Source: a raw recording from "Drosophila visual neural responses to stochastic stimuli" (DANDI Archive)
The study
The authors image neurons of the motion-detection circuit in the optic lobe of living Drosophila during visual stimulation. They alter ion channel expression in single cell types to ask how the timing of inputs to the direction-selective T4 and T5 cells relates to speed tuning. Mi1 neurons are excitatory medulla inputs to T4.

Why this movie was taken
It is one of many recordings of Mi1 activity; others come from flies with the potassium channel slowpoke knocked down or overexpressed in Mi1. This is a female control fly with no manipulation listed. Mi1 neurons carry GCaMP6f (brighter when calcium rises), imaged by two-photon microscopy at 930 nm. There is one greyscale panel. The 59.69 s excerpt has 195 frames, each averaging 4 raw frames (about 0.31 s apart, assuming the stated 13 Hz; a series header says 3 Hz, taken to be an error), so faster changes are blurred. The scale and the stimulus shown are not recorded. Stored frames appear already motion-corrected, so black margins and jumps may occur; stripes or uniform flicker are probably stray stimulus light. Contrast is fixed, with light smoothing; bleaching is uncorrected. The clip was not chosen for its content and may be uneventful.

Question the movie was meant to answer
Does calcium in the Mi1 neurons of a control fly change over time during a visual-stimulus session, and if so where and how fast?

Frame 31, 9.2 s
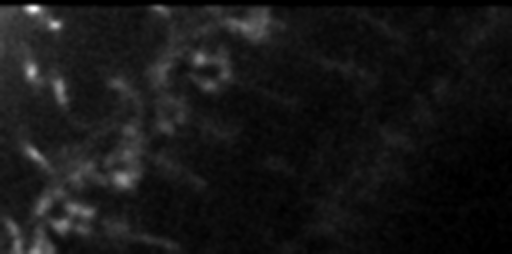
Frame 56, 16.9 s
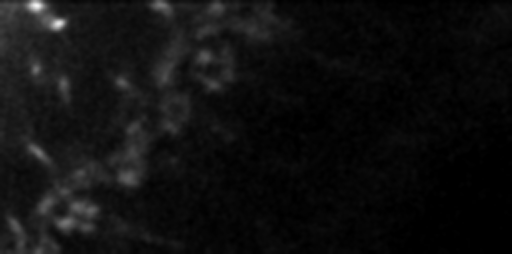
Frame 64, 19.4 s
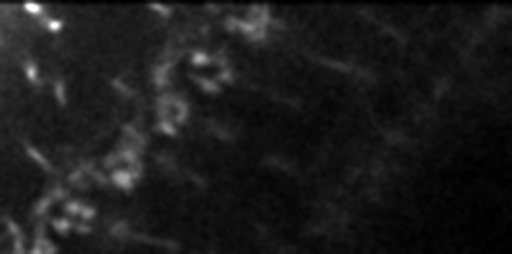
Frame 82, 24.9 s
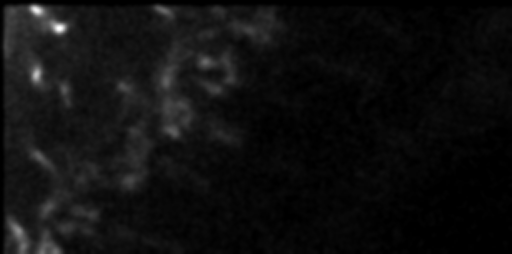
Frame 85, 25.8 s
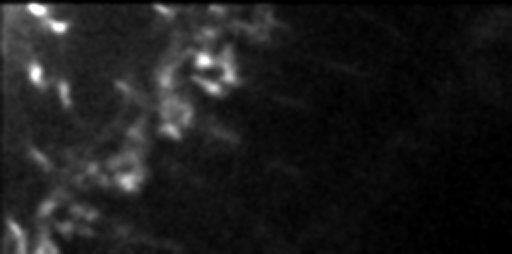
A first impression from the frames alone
Far side switches between bright and dim with an unusually steady 10 s period. The far neurites and surrounding tissue dim and recover together, in place, about 5 s bright and 5 s dim, throughout the clip. Proportional change in neurites, haze and gaps is expected from an altered light path rather than calcium in single processes. The steady period is the odd part. Inference: a free-running body rhythm would probably drift, so a clocked cause such as 5 s stimulus epochs, perhaps acting through fly movement, is attractive. Real widespread calcium seen with its out-of-focus signal is not fully excluded.

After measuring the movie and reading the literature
A ten-second shadow over half the picture
In one recording of a fly's visual brain, about half of the picture dims to roughly a third to a half and recovers six times in a minute, most likely because something changes the light path on that side and not because the nerve cells change their activity; what moves, and what times it, was not seen.

What could not be tested comes first: there was no stimulus log, red reference channel, fly video or unstimulated recording. The cause of the rhythm and any clock are therefore inferred.

The reader's observation holds. In this one recording the far side of the field brightens six times and dims six times in a minute, with fitted periods of 10.02±0.06 and 10.04±0.04 s, single intervals of 9.57-10.51 s, and stable bright and dim plateaux. Half the field takes part: 16 of 32 blocks have most of their variance at this period, and 17 of 32 change over 1.5-fold in both mean and fine contrast. The lower-left arbor does not.

A region dims, not a set of cells. Neurites, haze and an almost empty corner share one time course (r 0.97-0.99). The ratio climbs smoothly across the field. Structures stay in place (r 0.95-0.97) while their contrast falls about threefold, tracking the mean in 3 of 3 windows. Added stray light would not do this, and calcium should not scale gaps and corner alike. Exact proportionality needs a black level near 141-175, which is plausible but unknown; the far ratio is 2.0 to 3.2 depending on it. The image also shifts with the dimming, though registration may contribute.

Processing is an unlikely origin: 71 of 103 dim frames have no left margin, and an aliased 13 Hz rhythm would sweep phase across rows, which it does not. Excerpting does limit the count to six cycles.

Shading is thus supported at about 80%; the moving object is not seen. The stimulus clock is not supported. The jitter test cannot separate a clock from a fairly regular free rhythm (p 0.08, 0.47). The same fly's other recording dims widely (25 of 32 blocks) but no block carries the 10 s period. Its rises lean weakly to multiples of 5 s and its falls do not; some structures there do not dim, so calcium may contribute. The unshaded Mi1 arbor shows no reproducible 10 s response. Of four other flies, three have 0 of 32 such blocks and the slo-overexpression fly has 4; a synthetic shadow was detected in 16.

The paper was unavailable. The nearest work opened reports respiratory or digestive tissue occluding the adult nerve cord. What remains new is only a near-10 s regularity in one recording of one fly. Practical reading: far-side and upper-arbor traces here should not be taken as Mi1 calcium without correction.

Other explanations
1. Movement clocked by 5 s stimulus epochs (~35%). Needed test, the stimulus log, cannot be run. For: period 10.0 s; the same fly's other recording has rises leaning to multiples of 5 s (R 0.64, n=7 in a dark gap; 0.40, n=11 overall). Against: falls there do not lean (R 0.09-0.14); 0 of 32 blocks there carry 10.03 s; the unshaded left Mi1 arbor has no reproducible 10 s response (reliability -0.00, p 0.46), though a stimulus need not produce one there, and the two recordings may have had different stimuli.
2. Widespread calcium with out-of-focus glow (~15%). Needed test, a red channel, cannot be run. For: fast far-side changes correlate with the upper arbor (0.70), ring (0.59) and left arbor (0.40). Against: gaps and empty corner scale too; smooth gradient; left arbor unaffected at 10 s.
3. Axial shift or tilt without an occluder: inside the optical/mechanical class, about a fifth of it. Against: same structures in both phases, r 0.95-0.97.
4. Stray stimulus light (<2%): additive light would not change fine contrast about threefold.
5. Registration margins (<2%): 71 of 103 dim frames have no left margin.
6. Aliasing of a fast rhythm by sampling (~2%): 4-frame averaging cancels rhythms near 3.25 Hz and its multiples below 13 Hz; one near 13 Hz would sweep a full cycle across image rows, but the phase varies only 0.13 s across rows and 0.41 s across columns.

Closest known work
Nearest: PMC9411199 (opened, passages). Adult fly nerve cord, two-photon: infrequently, movements of respiratory or digestive tissues could occlude the cord (its Supplementary Fig. 7, not viewed). Same: tissue moving across the light path in a live fly. Different: nerve cord with implants, no 10 s period in the passages read. Left as new: only the near-10 s regularity in the optic lobe of one fly, in one of its two recordings.
PMC12214772 (opened, passages): larva; deformation and intervening scattering tissue cause spatially inhomogeneous intensity changes even with calcium-insensitive proteins. Different stage and crawling rhythm.
PMC8846588 (opened, passages): air sacs and tissue under the cuticle block adult brain imaging; a possible occluder, static there.
PMC13211874 (opened, passages): 5 s ON/5 s OFF full-field flashes, including Mi1 recordings; shows such a cycle is used in the field, not that it was used here.
PMC5830363 (attempted, unavailable). PMC5363830 (abstract only): crop contractions, a possible body source, untested.

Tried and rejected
- Stray additive light: rejected, fine contrast changes about threefold.
- Unaligned bright-on-dim regressions gave mixed slopes (0.86-2.61), not a uniform scaling; replaced by the aligned version.
- Left-arbor 10 s response: a fold suggested a bump at dim onset, but reliability was nil (p 0.46). The upper arbor (0.53, p 0.002) and weakly one ring (0.19, p 0.013) carry it, as the gradient predicts.
- Stronger fast activity in dim phases: 1 of 5 regions (ring, p 0.031, uncorrected), left arbor p 0.31; confounded by movement.
- Clock proof from jitter: not decisive.
- Aliasing: opposed by row and column phase.
- My earlier statement that four other flies lack the shading: narrowed to 3 of 4, since the overexpression fly has 4 of 32 blocks.

